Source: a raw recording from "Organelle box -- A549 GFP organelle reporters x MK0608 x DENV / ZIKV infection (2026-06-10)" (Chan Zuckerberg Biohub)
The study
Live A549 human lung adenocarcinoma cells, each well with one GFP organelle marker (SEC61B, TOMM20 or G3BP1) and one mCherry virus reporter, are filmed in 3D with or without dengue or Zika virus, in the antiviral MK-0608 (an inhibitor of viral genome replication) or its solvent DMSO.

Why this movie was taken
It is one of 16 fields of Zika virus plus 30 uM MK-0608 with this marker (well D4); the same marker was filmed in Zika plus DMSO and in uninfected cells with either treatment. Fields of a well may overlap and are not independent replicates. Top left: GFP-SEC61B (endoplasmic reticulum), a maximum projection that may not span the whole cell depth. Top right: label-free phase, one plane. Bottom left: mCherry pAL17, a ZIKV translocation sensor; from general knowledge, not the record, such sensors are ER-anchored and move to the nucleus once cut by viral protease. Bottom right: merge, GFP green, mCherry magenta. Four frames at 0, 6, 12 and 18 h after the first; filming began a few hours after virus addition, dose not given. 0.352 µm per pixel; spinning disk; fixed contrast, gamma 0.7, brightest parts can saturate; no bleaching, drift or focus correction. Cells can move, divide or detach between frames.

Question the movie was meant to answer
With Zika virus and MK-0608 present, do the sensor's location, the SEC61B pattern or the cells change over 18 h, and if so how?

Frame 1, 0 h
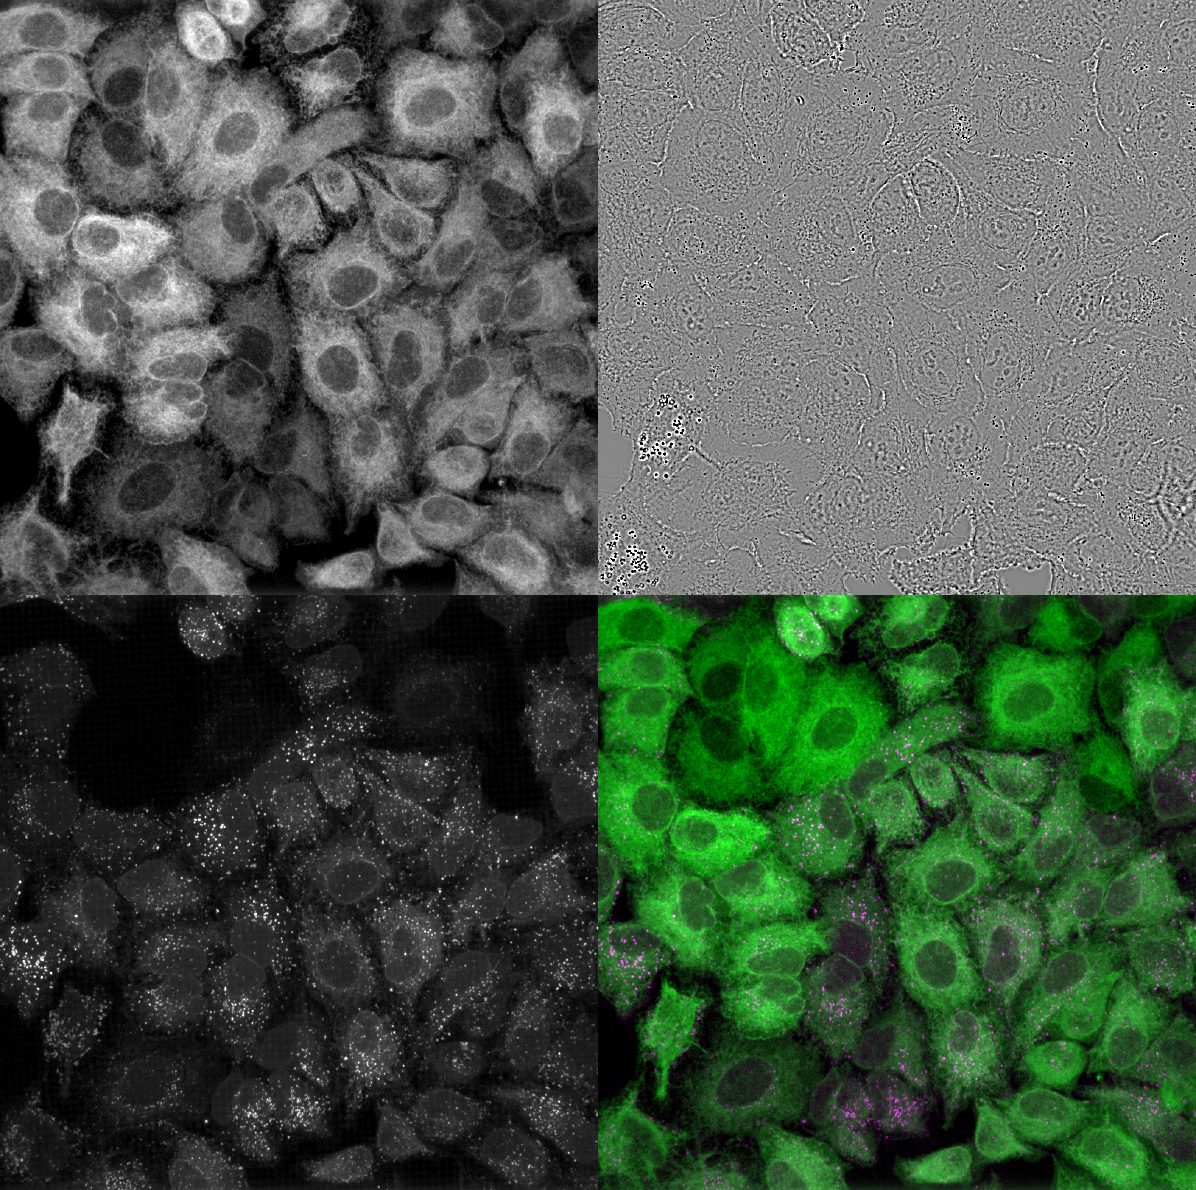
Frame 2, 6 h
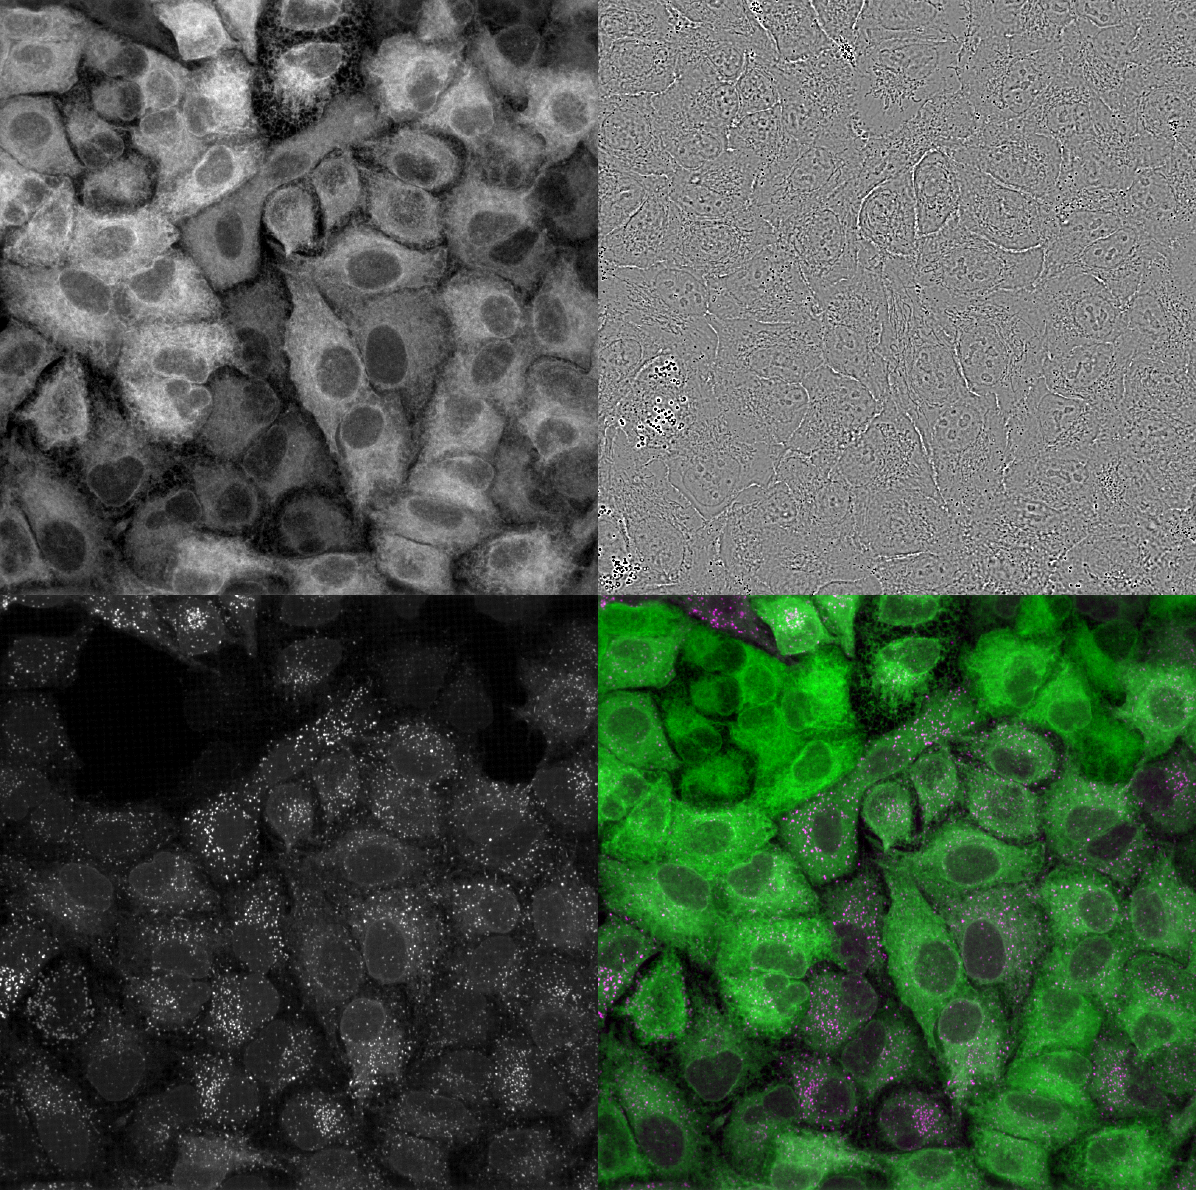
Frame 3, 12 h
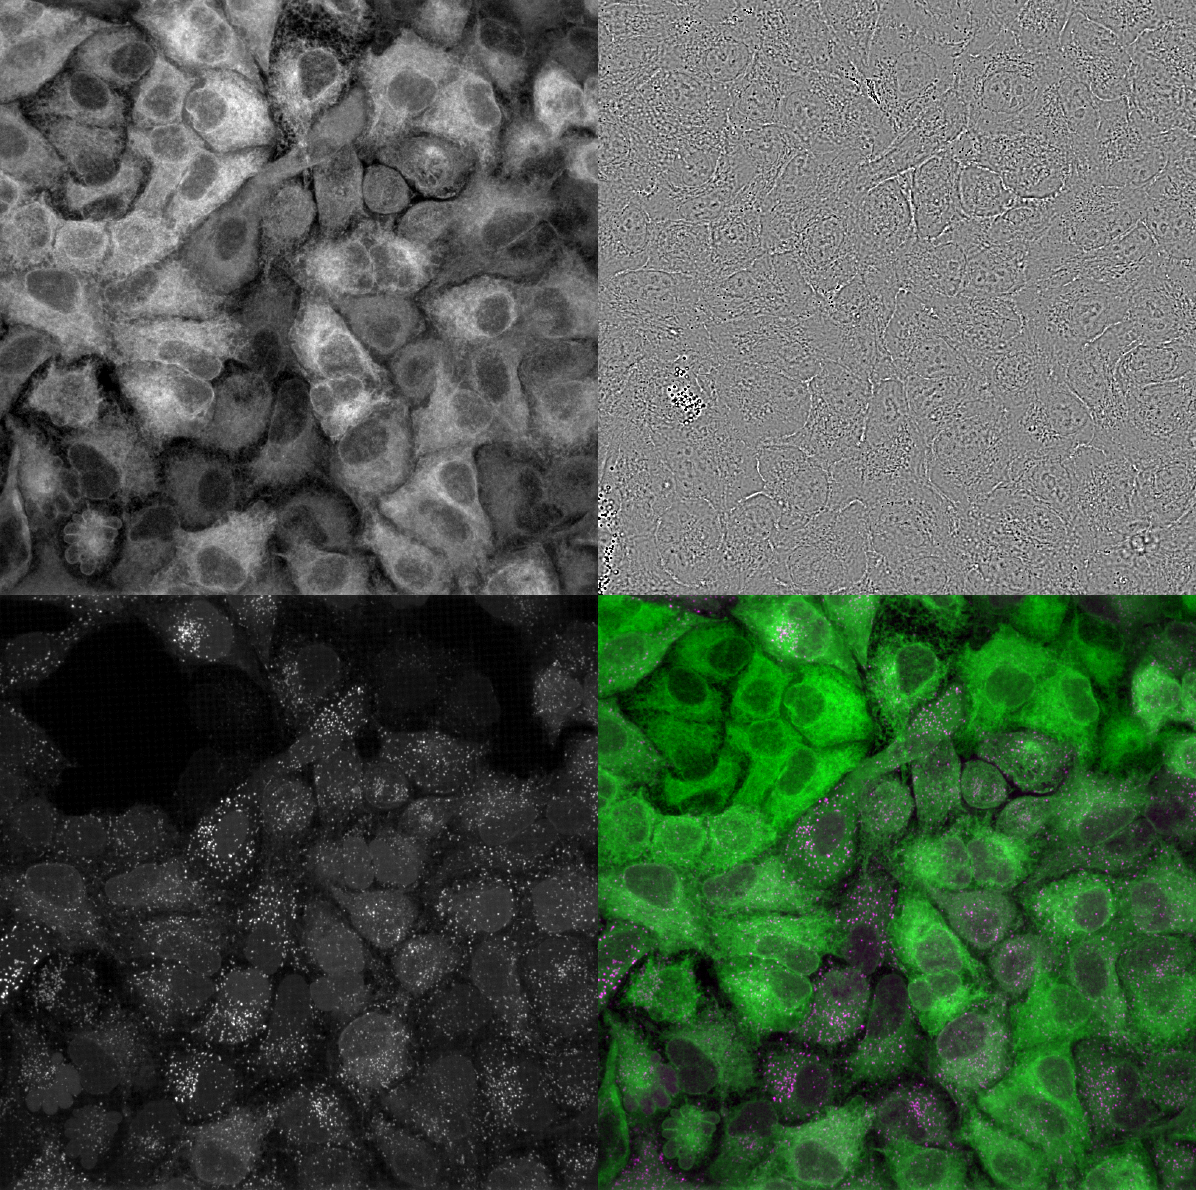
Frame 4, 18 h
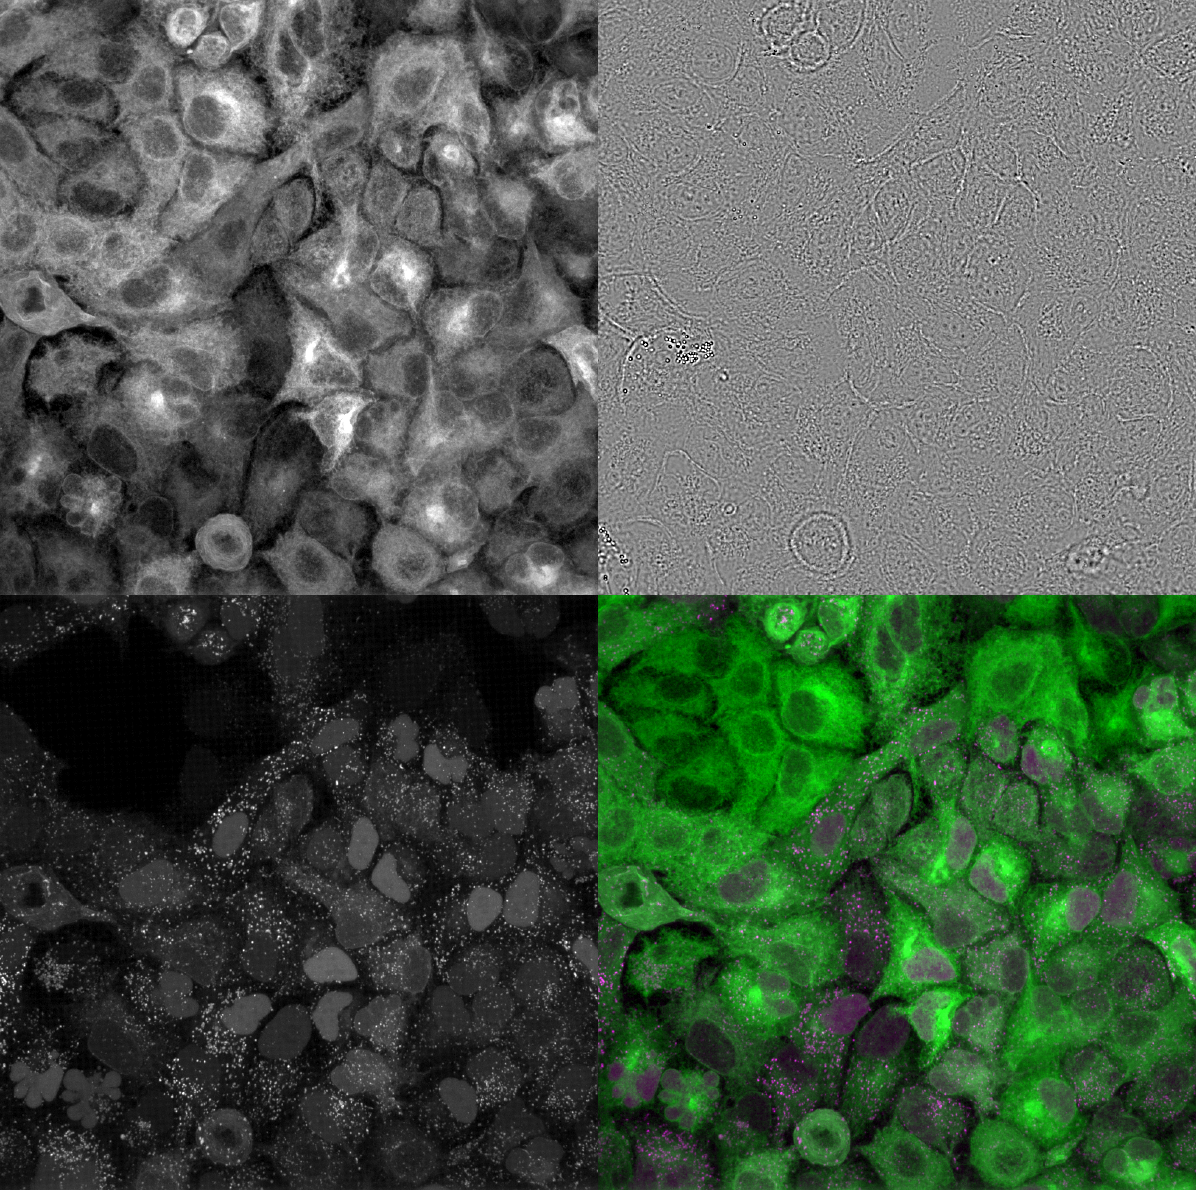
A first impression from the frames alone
ER condensation appears to precede sensor cleavage and may predict which cells fill. At 12 h two central pairs have denser SEC61B beside their nuclei and one cell right of the centre has a compact SEC61B patch, while their nuclei are not clearly filled. At 18 h these are among the cells with mCherry-filled nuclei and strong ER masses. The third pair lacks obvious ER condensation at 12 h and is not filled at 18 h. If this holds, ER reorganisation in drug-treated cells starts before enough protease has acted for the sensor to report it, perhaps driven by proteins translated from a few genomes. Recently divided cells are also thick, which could brighten a projection without virus.

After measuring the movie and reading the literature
Dense ER does not reliably precede Zika sensor
In drug-treated, Zika-exposed cells, only 2 of 17 tracked cells or dividing pairs that later lit up the virus sensor had gathered their endoplasmic reticulum clearly before the sensor moved, while 5 showed the sensor first, so gathered membrane is not a dependable early warning.

The tests that would settle this, 3D thickness and frames every 15-30 min, cannot be run on these movies. DMSO order was not measured, and cells were scored by one unblinded observer.

Flaviviruses rebuild the endoplasmic reticulum, and their protease frees this sensor to enter the nucleus. The first reader proposed that under MK-0608 the ER gathers first and marks the cells that will fill.

Seen: two central pairs, each apparently daughters of one 6 h cell, have about 45% more perinuclear SEC61B at 12 h, and all four nuclei are filled at 18 h. The gain survives random shifts of the measuring spots. The third pair gained about 4% and did not fill. The cell right of centre had no gain at 12 h (427, then 436).

A projected ER lying over a nucleus can brighten it, so I used the mCherry/SEC61B ratio of nucleus over cytoplasm. Pair B and the right-hand cell had already risen by 42%, beyond any of 11 uninfected tracks (maximum 15%). Pair A had not, although its raw nuclear signal rose 56%, more than any uninfected track (31%). A is therefore only a candidate for ER-first.

Across 17 filling lineages in two fields, 2 were ER-only at 12 h, 5 both, 5 sensor-only and 5 neither. An ER-first rule thus misses most. Against my reading, ER gains above 20% occurred in 7 of 17 fillers, 1 of 12 non-fillers and 0 of 11 uninfected tracks, so a gain may be specific when present. Also against it, the corrected sensor ratio did not predict filling in the main field (AUC 0.48, against 0.68 for ER), and the raw nuclear gain, the best pooled predictor (0.85), also rises in unfilled and uninfected cells. I cannot say that either feature is the better predictor.

Could the projection have made this? Saturation and field-wide changes did not. Thickness after division could contribute: the ER-first cases are new pairs, and only three control pairs were measured (gains of 1-10%). The 6 h interval hides order within the 5 'both' lineages.

Inference, about 60%: both signals follow viral protein load and their visible order varies. A true ER-first minority remains possible, about 25%. That the dense ER is viral is untested.

The record has no paper. The nearest opened paper, PMC9640912, shows correlated nuclear reporter and perinuclear ER in dengue. PMC10754076 shows Zika proteins without the polymerase gathering ER, a plausible mechanism under this drug. In the searches made I found no report of the order under a polymerase inhibitor; it stays open here.

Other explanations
1) True ER-first order in a subset. For: A and the D4_10 pair (gC x1.44 and x1.70; DR x1.00 and x1.08, jitter 0.82-1.29 and 0.87-1.21), 7/17 vs 1/12 vs 0/11; Zika NS1-4B alone cluster ER (PMC10754076). Against: A's raw nuclear signal rose x1.56; 5 fillers are sensor-only. Likelihood 0.25.
2) Only thickness after division. For: A, B and the D4_10 pair are recent pairs. Against: two presumed uninfected pairs gained 1% and 10% (1% and 9%), unfilled pair C about 4%. Only three control pairs, so likelihood 0.15 as sole cause of the 12 h density; may contribute.
3) Display, saturation or drift. Against: checks. <0.05.
4) Division resets the nuclear sensor pool, delaying visible filling in pairs. Not testable at 6 h.

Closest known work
Nearest: PMC9640912 (opened, passages). FlavER, an ER-anchored protease-released nuclear reporter with an ER marker, dengue, U2OS, every 20 min. Nuclear reporter rises from ~8 h; perinuclear ER intensity correlates with it. Same: both readouts in single living cells. Differs: dengue, no drug; passages read give correlation, not order. Captions suggest Figures 7-8 plot both; not seen. Left as new: only the order in Zika with a polymerase inhibitor, which these data do not settle.
PMC10754076 (opened): Zika gathers ER into perinuclear compartments in HeLa, synchronous with viral RNA from 16 h; NS1-4B suffice. Differs: no cleavage sensor; no polymerase inhibitor in passages read.
PMC4862633 (opened, passages): 7DMA against Zika in Vero; can be added to ~10 h; antigen blocked at high but not lower doses. That 7DMA is MK-0608 is from general knowledge. Differs: no ER or sensor imaging.
PMC7600424 and PMC12336820 (abstracts only): enterovirus and orthoflavivirus protease reporters.

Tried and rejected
Automatic densest-patch search picked neighbouring cells, replaced by own-cell spots. Automatic ER-patch counts called 15-34 patches in the uninfected field, not used. Raw N/C change as predictor: AUC 0.63, p 0.24. P values in a check (ER 0.13, nuclear 0.002, DR 0.03) treat cells as independent and are dropped in favour of counts and jitter ranges. Absolute ER density at 12 h: rho 0.31, p 0.12 in the main field (flawed patch finder); rho 0.48, p 0.04 with final nuclear level but -0.08 with final N/C in D4_10. Not run: order in DMSO (by 6 h many cells show both), 3D thickness and 15-30 min timing (data not available here), blinded scoring.

